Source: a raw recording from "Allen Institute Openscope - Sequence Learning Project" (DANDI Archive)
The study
Head-fixed mice on a running wheel passively watch three 2 s natural movie clips (A, B, C) while several visual cortical areas are imaged at two depths each. Random-order sessions come before and after training on the sequence A-B-C. The study asks whether cortical neurons come to predict a learned sequence.

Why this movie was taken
It is one recording of many, a random-order session with no earlier training on record; it was not chosen for what it shows. Awake male mouse 686381, 118 days old (Cux2-CreERT2;Camk2a-tTA;Ai93), GCaMP6f in upper-layer excitatory neurons (brighter when a cell fires). Two-photon imaging of lateromedial visual cortex (LM), 187 µm deep, 38 min into the session. Left: fluorescence. Right: dF/F against each pixel's median in this clip, 0 to +72%, smoothed more; flickering speckle is noise. 142 frames over 59.32 s, about 0.42 s apart, each averaging 4 raw frames; 1.21 µm per pixel. Motion-corrected, cropped, shrunk. Stimuli follow back to back from B at 0.8 s, including grey at 2.8-6.8 and 38.9-44.9 s and B at 6.8-14.8 s. Mean running speed is mostly 28-49 cm/s, but 10 at 24-27 s.

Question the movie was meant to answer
Which cells in this LM field change in fluorescence, when, and is there any relation to the clips, grey screen or running?

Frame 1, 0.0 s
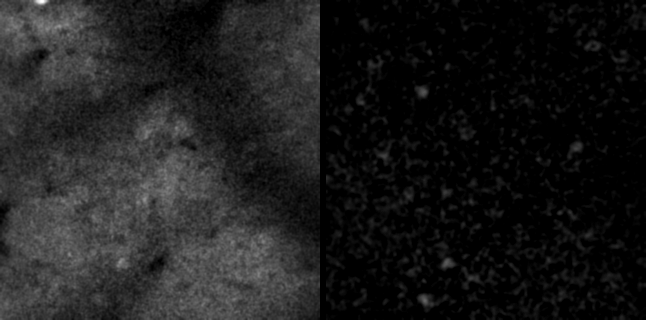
The system is a patch of layer 2/3 in LM, a higher visual area that receives much of its input from V1. Its excitatory neurons carry GCaMP6f: spikes open voltage-gated calcium channels, calcium binds the sensor, and the cell brightens within a fraction of a second, then fades over roughly a second or less. Each 0.42 s frame therefore shows bursts of firing rather than single spikes. Between the somata, dendrites and axons form a diffusely fluorescent neuropil. The broad dark bands are probably shadows of surface vessels, and the small dark gaps vessels crossing the plane.

The recording asks which cells follow clips A, B and C, the grey screen or running. In other work, locomotion often raises activity in V1, while in higher visual areas the sign varies (PMC8967903). With no earlier training on record, nothing here can yet be called sequence prediction.

At 0.0 s the mouse is 1.2 s into clip A, not looking at a blank screen, yet the population is mostly quiet. A few scattered, soma-sized spots are modestly above their medians, including a faint ring near the upper right, as expected when the sensor is excluded from the nucleus. These are probably weakly active cells or decaying responses to A; one frame cannot tell. The very bright body at the upper edge barely registers in dF/F, so its brightness is close to its usual level, not a current burst.

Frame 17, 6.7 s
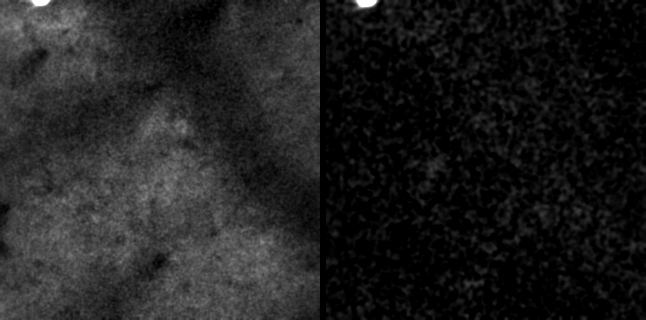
The LM population fires sparsely, with different neurons active from moment to moment. At 0.4-0.8 s, as clip A ends, a left-central cell with a process briefly brightens and is gone by 1.3 s. During B, a cell left of the centre lights at 1.3 s with a short process attached; at 2.1 s a compact structure at lower right, perhaps a dendrite or the edge of a soma, and a cell at upper left take over. At 2.5 s, 1.7 s into B, a soma at the left edge and a cell at the bottom edge become the brightest, then fade as grey starts at 2.8 s. A round soma at lower left is lit 0.6 s into grey and nearly dark by 4.6 s.

The strongest event is in the bright neuron at the upper edge. From 3.8 s, about 1 s into grey, its soma brightens, and by 4.6 s its radiating dendrites fill too, as in a strong burst. The dendrites fade by 5.5 s, but soma and nearest processes brighten again at 5.9-6.7 s, so the neuron probably keeps firing rather than only clearing calcium slowly.

It burst about 1 s after the clip ended while the mouse ran fast. One event cannot tell a delayed response to grey from chance, and one presentation cannot establish tuning.

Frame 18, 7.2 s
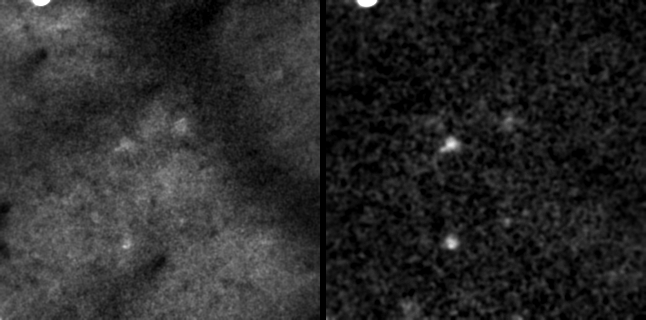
Several LM neurons begin firing as B returns after grey. Between 6.7 s and 7.2 s, so within about 0.4 s of B's onset at 6.8 s, two soma-sized structures left of the midline go from background to strong calcium signals. The upper one has a short process attached, probably a proximal dendrite sharing the spike-driven calcium entry. A third cell, up and to the right, and a few small spots rise more weakly, so the somatic response is sparse. The diffuse background also rises by about a tenth, in the dark vessel shadows as well as the tissue; neuropil driven by the movie could do this, but screen light or out-of-focus fluorescence may contribute.

The timing fits visual drive reaching LM, but the contrast change from grey, or a chance coincidence during fast running, could also explain it. The upper cell appears to be the one with a process that lit at 1.3 s, about 0.5 s after the earlier B onset, which favours a repeatable response. The B repeats now starting can test this.

The neuron at the upper edge stays high from its grey-period burst, so its signal is not a new response to B.

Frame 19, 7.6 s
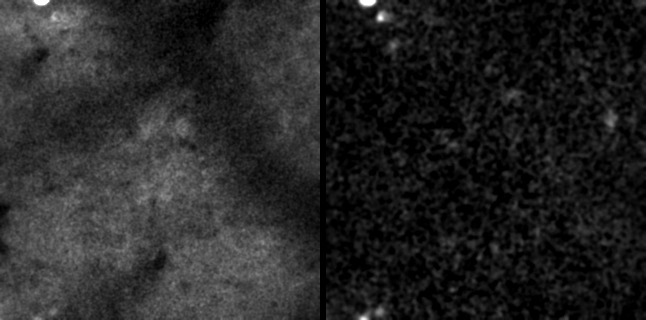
Activity passes from one small group of LM neurons to another within a single frame. The two cells that fired just after B's onset are almost back to background by 7.6 s, about 0.8 s into the clip, leaving only a trace where the upper one and its process were. In other work GCaMP6f loses half its signal within a few tenths of a second after a few spikes, so they probably fired a brief burst and then stopped.

Meanwhile a compact structure beside the bright neuron at the upper edge lights up, as do two at the lower left edge and, more weakly, a spot at far right. The first could be a separate soma or a dendrite of its bright neighbour, which stays high.

Different cells following different moments of the natural movie would produce such a handover, but so would spontaneous firing. If the clip drives it, the onset pair should return shortly after B restarts at 8.8 s.

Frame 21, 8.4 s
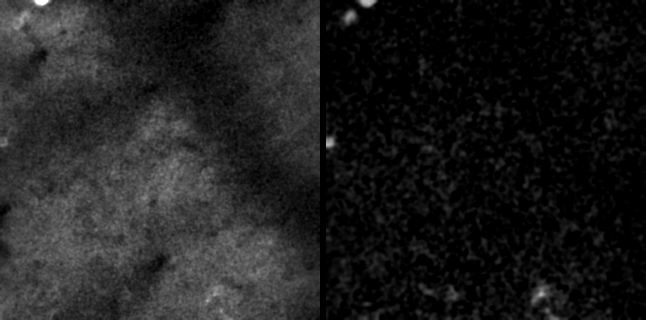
Activity in LM keeps moving between small groups of neurons as B nears its end. At 8.0 s, 1.2 s into the clip, a compact lower-right structure brightens for one frame and a soma near the upper-edge neuron begins a rise that lasts to 8.4 s. The structure on that neuron's other side fades over the same interval. The same lower-right structure and that soma also brightened at 2.1 s, 1.3 s into the previous B. They are probably following a particular moment of the movie, although two presentations could match by chance.

By 8.4 s, 1.6 s into B, a soma at the left edge and a ring-shaped one near the bottom appear. The left-edge soma also lit 1.7 s into the previous B, so it is probably firing at a late moment of the clip. The neuropil dims at the same time, but the fine structure of the tissue stays in register, which makes a focus shift an unlikely explanation.

The upper-edge neuron finally dims but stays above its median, consistent with its grey-period burst subsiding.

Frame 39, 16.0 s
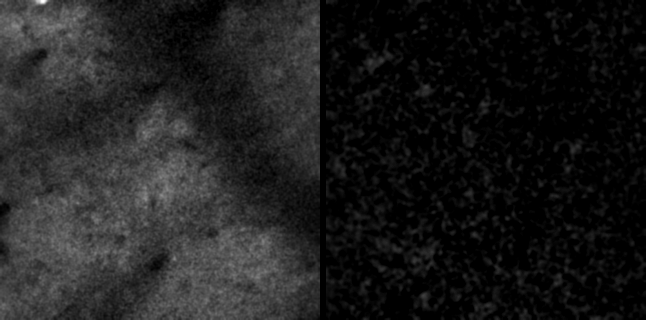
LM neurons now repeat their firing in step with clip B, which suggests that moments of the movie drive them. The upper cell of the onset pair returns, more weakly, at 9.3, 11.4 and 13.0 s, 0.2-0.6 s into each repeat; its lower partner does not, so that one was not reliably driven by B. The structure beside the upper-edge neuron lights again at 9.7, 11.8 and 13.5 s, 0.7-1.0 s in. The soma on that neuron's other side follows at 10.1, 12.2 and 14.3 s, 1.3-1.5 s in. The left-edge soma and a bottom-edge cell are strong at 8.8, 10.5, 12.6 and 14.7 s, near or just after the end of every B.

A begins at 14.8 s. At 15.6 s, 0.8 s in, somata left of the lower centre, at upper left and toward the right, all silent through the B run, light weakly. By 16.0 s the B cells and these are near their medians, as clip selectivity would predict.

Steady fast running cannot easily set this timing. Repetition shows a visual response, not learned prediction. The upper-edge neuron is back near its median by 9.7 s.

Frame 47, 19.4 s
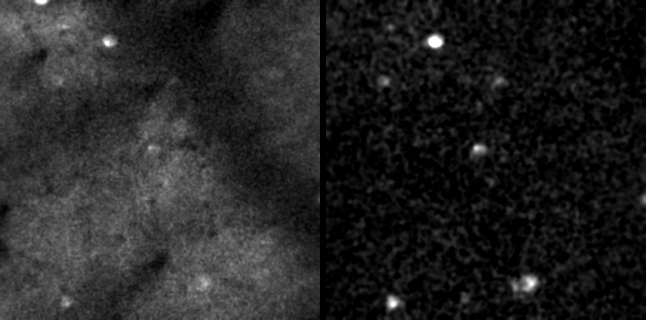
LM activity changes to different groups of neurons across A, grey and C. At 16.4 s, 1.6 s into A, an upper-left soma and a left-central cell with fine processes brighten and are gone by 17.2 s. They are the cells that lit at 0.4 s, at the same phase of the previous A, so they probably follow a late moment of that clip. Grey starts at 16.8 s, and a lower-left soma becomes the only clearly active cell at 17.2-17.7 s, nearly dark by 18.1 s, as after a brief burst. It also lit 0.6 s into the first grey, so it may respond when a clip gives way to grey. The upper-edge neuron, which burst in that grey, stays silent in this one.

C begins at 18.8 s and a broader response builds. An upper soma and a central one are lit by 18.9 s, and the upper one strengthens by 19.4 s as cells at bottom left, lower right and elsewhere join. Staggered recruitment suits input reaching LM as the clip unfolds, though chance cannot be excluded without repeats.

The background also rises, probably through neuropil activity, though screen light could contribute. Fast running alone poorly explains these switches.

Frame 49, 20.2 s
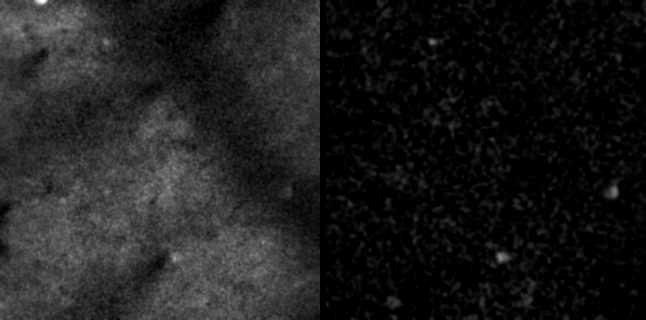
The broad response ends quickly, leaving LM with a smaller, changing set of active neurons. The upper and central somata, which peaked about 0.6 s after the 18.8 s changeover, fall sharply by 19.8 s. The central one is almost gone and the upper leaves only a trace by 20.2 s, as expected if their bursts stopped and calcium was cleared. The bottom-left cell stays strong to 19.8 s before collapsing, so it probably fired longer.

A compact structure beside a dark, probably vascular gap lights at 19.8 s and is already fading at 20.2 s, when a soma toward the right edge appears weakly. This staggering suits neurons following different moments of the stimulus, though one presentation cannot exclude spontaneous firing.

The diffuse background also drops, which fits fading neuropil input, but a light or focus change remains possible. Running is still fast, so slowing is an unlikely cause of this decline.

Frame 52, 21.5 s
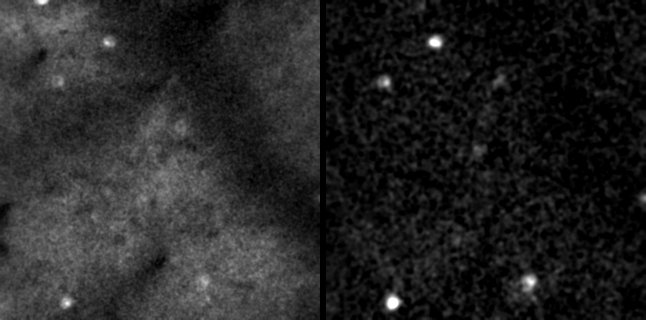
LM neurons hand over from a late-C group to an onset group that has fired before, because C restarts, which favours visual drive over chance. At 20.6 s, 1.8 s into C, a left-central cell with a short process, somata at upper left and near the bottom edge, and smaller spots brighten together while the right-edge soma stays active. Nearly all are faint or gone by 21.0 s, as after a brief burst. The left-central cell lies about 60 µm from the one that fired late in A at 16.4 s, so the two clips recruit different cells there.

After the second C begins at 20.8 s, the upper soma is strongly active at 21.0 s alongside a weaker central spot. By 21.5 s the bottom-left cell joins, with cells at lower right and upper left. The upper and bottom-left cells had almost returned to baseline, so they are firing anew. Their order and delays match those after 18.8 s. None of these cells responded at B's onsets, so a general response to changeovers explains them poorly.

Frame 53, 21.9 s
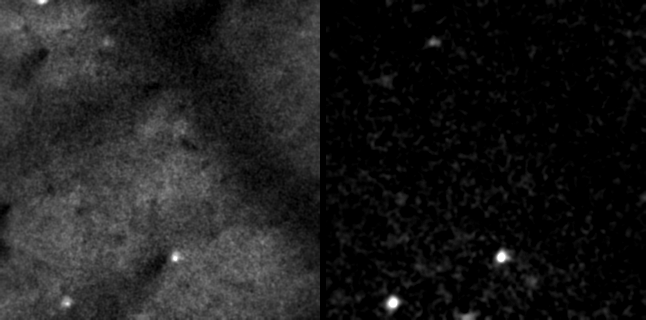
The LM population replays, step for step, the firing order it showed one stimulus earlier, as expected of neurons driven by clip C, which is now repeating. At 21.9 s, 1.1 s into the clip, a compact structure beside the dark, probably vascular gap goes from background to one of the strongest signals in the field. The same structure lit at 19.8 s, 1.0 s into the first C. As then, the upper soma has fallen to a trace while the bottom-left cell stays strong, so the two probably differ in how long they fire.

A general response to changeover poorly explains a cell that fires a full second later; following a particular moment of the movie fits better, though two presentations remain few.

The upper-left and lower-right cells also fade, and a bottom-edge spot appears weakly. The diffuse background drops by about 6%, perhaps as neuropil input declines or the screen darkens; the tissue stays in register, so movement within the plane is not the cause.

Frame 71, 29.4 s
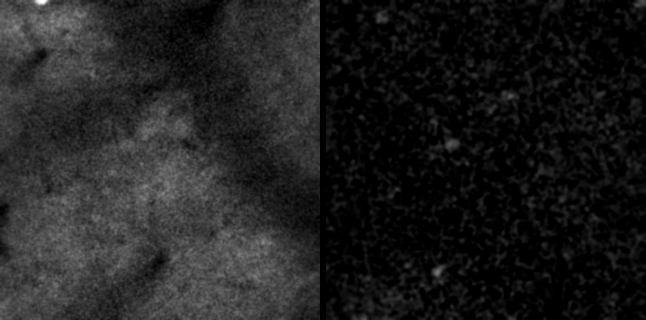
LM's clip groups keep appearing when the mouse slows, so most of these responses do not need fast running. At 23.6 s, 0.8 s into A, the soma left of the lower centre, an upper-left soma and a right-hand cell are bright, as they were more weakly at 15.6 s. C begins at 24.9 s with speed averaging about 10 cm/s. The upper soma lights at 25.2 s, and by 25.7 s the bottom-left cell is strong, with upper-left, lower-right and bottom-edge structures. The structure beside the vascular gap almost fails, though: dF/F reaches about 0.17, against 0.7-0.95 in the two earlier Cs, and the central onset cell is weak too. At 26.5 s the late-C left-central cell with a process is stronger than before. Slowing may therefore weaken some responses and spare others, but one presentation cannot separate this from ordinary variability.

At 26.9 s, as grey starts, a central soma is brightest and the left-central cell is fading. The lower-left soma then rises and is almost alone by 28.2 s, the third change from clip to grey at which it has fired. The upper-edge neuron stays silent in this grey. B follows at 28.9 s: its onset cell lights at 29.0 s and is fading by 29.4 s.

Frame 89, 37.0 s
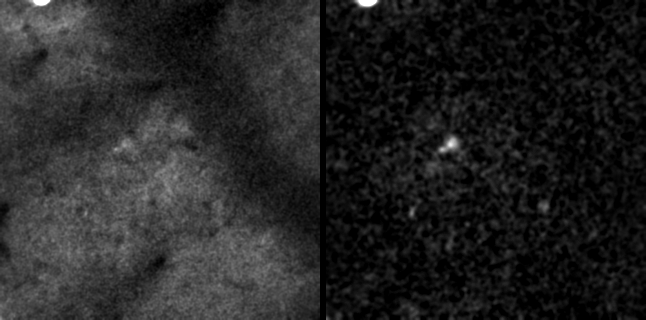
LM neurons fire as clip-specific groups in turn, and two cells fire in grey. At 30.7 s, 1.8 s into B, the left-edge soma and a bottom-edge structure are active, as in earlier Bs. At 33.2 s, 0.3 s into A, the soma left of the lower centre lights with one near the upper edge that earlier As did not recruit. By 34.5 s, 1.6 s in, an upper-left soma and the left-central A cell replace them, as at 16.4 s.

The lower-left soma fires soon after grey begins at both 30.9 and 34.9 s and is almost alone at 32.0 and 35.8 s. It has now fired at every change from a clip to grey, after A, B and C alike, so it probably responds to a clip ending or to the blank screen.

The upper-edge neuron bursts in both of these greys: at 32.8 s, 1.9 s in, and at 36.2 s, 1.3 s in, with faintly lit dendrites. The first fades within about 0.4 s once A starts. Its earlier burst was also in grey, though it stayed silent in the greys at 16.8 and 26.9 s. At 37.0 s, 0.1 s into a new B, the B onset cell with its short process lights.

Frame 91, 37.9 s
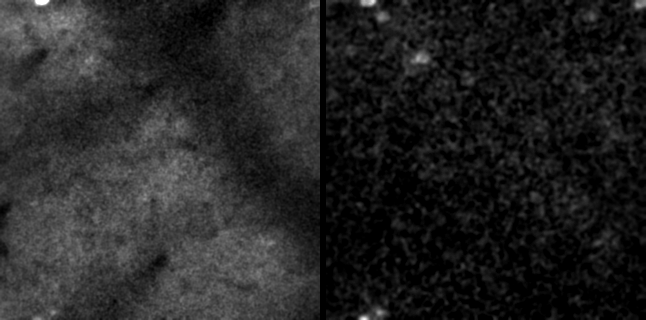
LM hands over from B's brief onset response to a scattered group of neurons about 1 s into the clip. The onset cell, lit just after B began at 36.9 s, has lost its process signal by 37.4 s and is gone by 37.9 s, as expected if it stopped firing and its thin process cleared calcium first. By 37.9 s an upper soma has lit, along with small structures beside the upper-edge neuron, at the bottom-left edge and in the far upper-right corner.

The edge group is the one active 0.7-1.0 s into earlier Bs. The upper soma is new to B: it lies about 28 µm from the upper soma of C, and it did not respond in the earlier B presentations. The same clip can therefore recruit an additional neuron on one presentation, through variable gain, eye position or state.

The upper-edge neuron fades from 37.4 s, after grey has given way to B, much as it did when B followed the first long grey; its firing has probably stopped.

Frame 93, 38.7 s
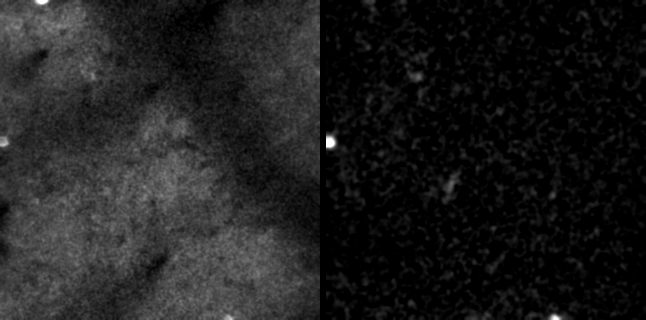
LM completes B's firing order. By 38.3 s, about 1.4 s into it, the bottom-left edge cells have gone quiet and a soma on the upper-edge neuron's other side is weakly lit, as at 12.2 s, 1.4 s into an earlier B. By 38.7 s that soma has faded, and the left-edge soma and a bottom-edge cell have jumped from background to strong signals, as they did near the end of every earlier B. These neurons probably each follow a particular moment of the movie. Grey begins only at 38.9 s, so its onset cannot have driven them.

The upper soma peaks at 38.3 s and is nearly gone by 38.7 s, as after a brief burst; a faint spot just below it may be another cell. A left-central elongated structure, probably a process, appears weakly, as it did late in the B that ended at 14.8 s. Grey can now show whether the late-B cells stop without the movie.

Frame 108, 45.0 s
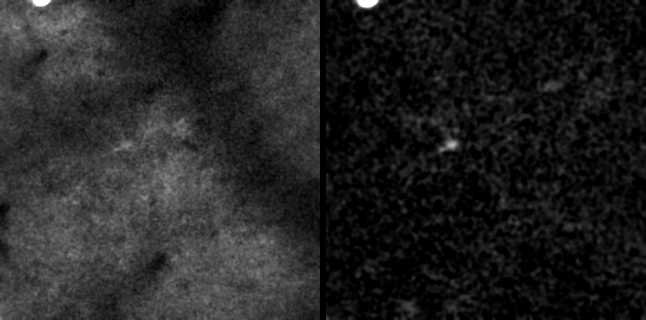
Grey quiets most of the LM field, as expected if the movie drives most of this firing. By 39.5 s, 0.6 s into grey, the left-edge and bottom-edge late-B cells are back near baseline, and the lower-left soma is lit instead. It has now fired at all six changes from a clip to grey, after A, B and C, but it stays silent as grey continues past 40.9 and 42.9 s. It therefore marks the change from clip to grey rather than grey itself; a response to the clip's end or to the luminance change would both fit.

The upper-edge neuron bursts again between 40.0 and 40.8 s, 1.1-1.9 s into grey, filling its soma and dendrites. Its soma stays high for the rest of this 6 s grey, and soma and nearest processes brighten again at 41.7 and 44.2 s, so it probably keeps firing in bouts rather than clearing calcium slowly. All four of its bursts so far began in grey, 1-2 s after a clip ended, although two other greys passed without one.

At 45.0 s, about 0.1 s after B replaces grey, the left-central cell with a short process lights, as it did at earlier B onsets, so visual drive is the likelier cause.

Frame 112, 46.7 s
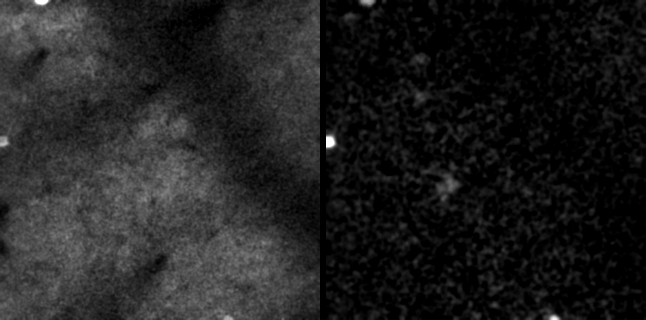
LM runs through B's firing order once more, now straight after 6 s of grey. By 45.9 s, 1.0 s into B, the left-central onset cell is silent, and the structure beside the upper-edge neuron is lit with small spots at the bottom-left edge and far upper-right corner. At 46.3 s the soma on that neuron's other side joins as an upper soma briefly fires strongly, the one that joined the previous B but not the earlier ones. Both are nearly dark by 46.7 s, when the left-edge soma and a bottom-edge cell switch on, 1.8 s into the clip.

The same order has followed A, grey and B itself, so it depends on the current movie more than on what came before. The onset cell has fired at the start of each B, which makes a spontaneous start in grey unlikely.

The upper-edge neuron stays high through 45.9 s and then falls sharply, more than halving in about 0.8 s by 46.7 s. So rapid a fall means its calcium is cleared quickly, so its long plateau in grey was probably continued firing that stopped only after the movie returned.

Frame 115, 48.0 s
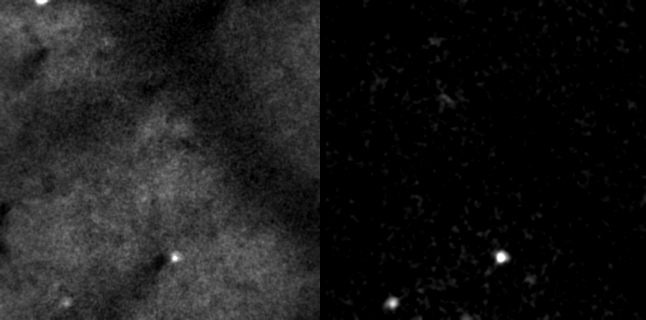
LM switches from its late-B cells to the firing order of clip C, which starts at 46.9 s. The left-edge soma fades through 47.1 s as the upper soma lights with a weaker central spot, 0.2 s into C. By 47.5 s the bottom-left cell is strong, with upper-left and lower-right cells. At 48.0 s, 1.1 s in, the structure beside the vascular gap jumps from background to the strongest signal, while the upper soma leaves only a trace and the bottom-left cell outlasts it. That structure is back to full strength with the mouse running fast, after nearly failing in the C seen during slow running.

This sequence now follows B, whereas earlier it followed grey, A or C itself, so the current movie seems to set it. That argues for visual drive, not learned prediction.

The diffuse background drops by about a tenth 1.1 s in, again at this phase of C, which suggests a clip-locked cause such as neuropil activity or screen light. The upper-edge neuron is back near its median.

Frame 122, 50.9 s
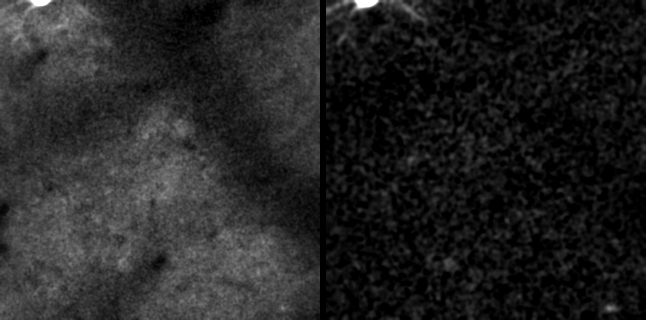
LM finishes C's firing order, then nearly falls silent in grey before its strongest burster fires again. At 48.4 s, 1.5 s into C, the structure beside the vascular gap is fading as left-central patches, the right-edge soma and a bottom-edge structure light weakly. By 48.8 s upper-left and central structures join. This resembles 20.2-20.6 s, at the same clip phase, so the late cells probably follow this clip too.

Grey starts at 48.9 s, and the lower-left soma lights at 49.2 s, is almost alone at 49.6 s and is fading by 50.1 s. It has now fired at all seven changes from a clip to grey.

The upper-edge neuron then bursts between 50.5 and 50.9 s, its soma and dendrites filling together, about 2 s into grey and too early to owe much to A, which starts at 50.9 s. Every burst of this neuron so far has begun 1-2 s into grey, in five of the seven grey periods. A delayed response to losing the movie fits, and fast running without matching visual flow could contribute, but the two silent greys show that grey alone is not enough.

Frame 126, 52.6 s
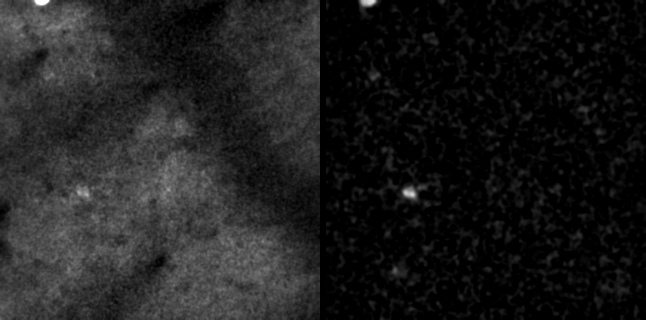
LM answers A, which starts at 50.9 s, with a brief, scattered response, nearly falls silent, then recruits a late cell. At 51.3 s, 0.4 s in, the round soma left of the lower centre lights strongly, with weaker upper-left and right-hand cells. These are the cells active 0.3-0.8 s into A at 15.6, 23.6 and 33.2-33.7 s. By 51.7 s the first is fading while the upper-left soma persists and a bottom-edge cell and a pinpoint central spot, perhaps a process, join. Nearly all are dark by 52.2 s.

At 52.6 s, 1.7 s in, the left-central A cell fires with a faint process and a weak upper-left spot, as at 16.4 and 34.5 s at similar phases. It is not the left-central cell that fires late in C, so A and C are carried by different neurons here.

The diffuse background rises at A's onset and drops again by 52.2 s, so such drops are not specific to C. The upper-edge neuron's dendrites darken by 51.3 s while its soma declines by 52.6 s, now that the movie has replaced grey.

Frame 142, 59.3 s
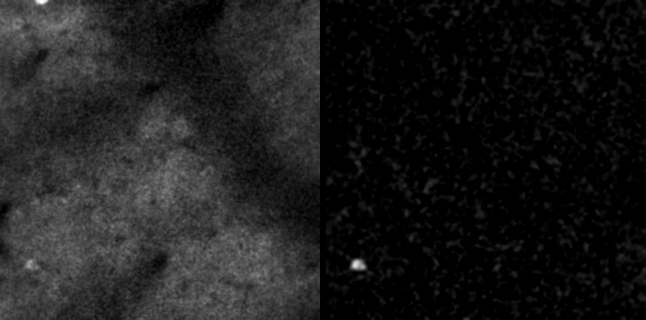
LM runs through C, B, A and grey once more, each with its own cells. At 53.9 s, 1.0 s into C, the structure beside the vascular gap and the bottom-left cell are strong, with the upper soma a weak trace, as at 21.9 and 48.0 s. By 54.7 s, 1.8 s in, left-central, upper-left, right-edge and bottom-edge cells have replaced them, as at 20.6 s.

B starts at 54.9 s: its onset cell lights by 55.1 s, the upper-right corner and lower-right structures follow to 56.0 s, and the left-edge soma and bottom-edge cell fire strongly at 56.8 s, 1.9 s in, so B's order is intact though its middle is weak. In A, a soma left of the lower centre is faint at 57.6 s, LM is nearly silent at 58.1 s, and the left-central A cell returns at 58.5 s. Grey begins at 58.9 s, and the lower-left soma fires almost alone by 59.3 s, its eighth response in eight changes from a clip to grey.

Overall, firing follows clip moments, and in two cells grey, more closely than running, and nothing here requires learned prediction.

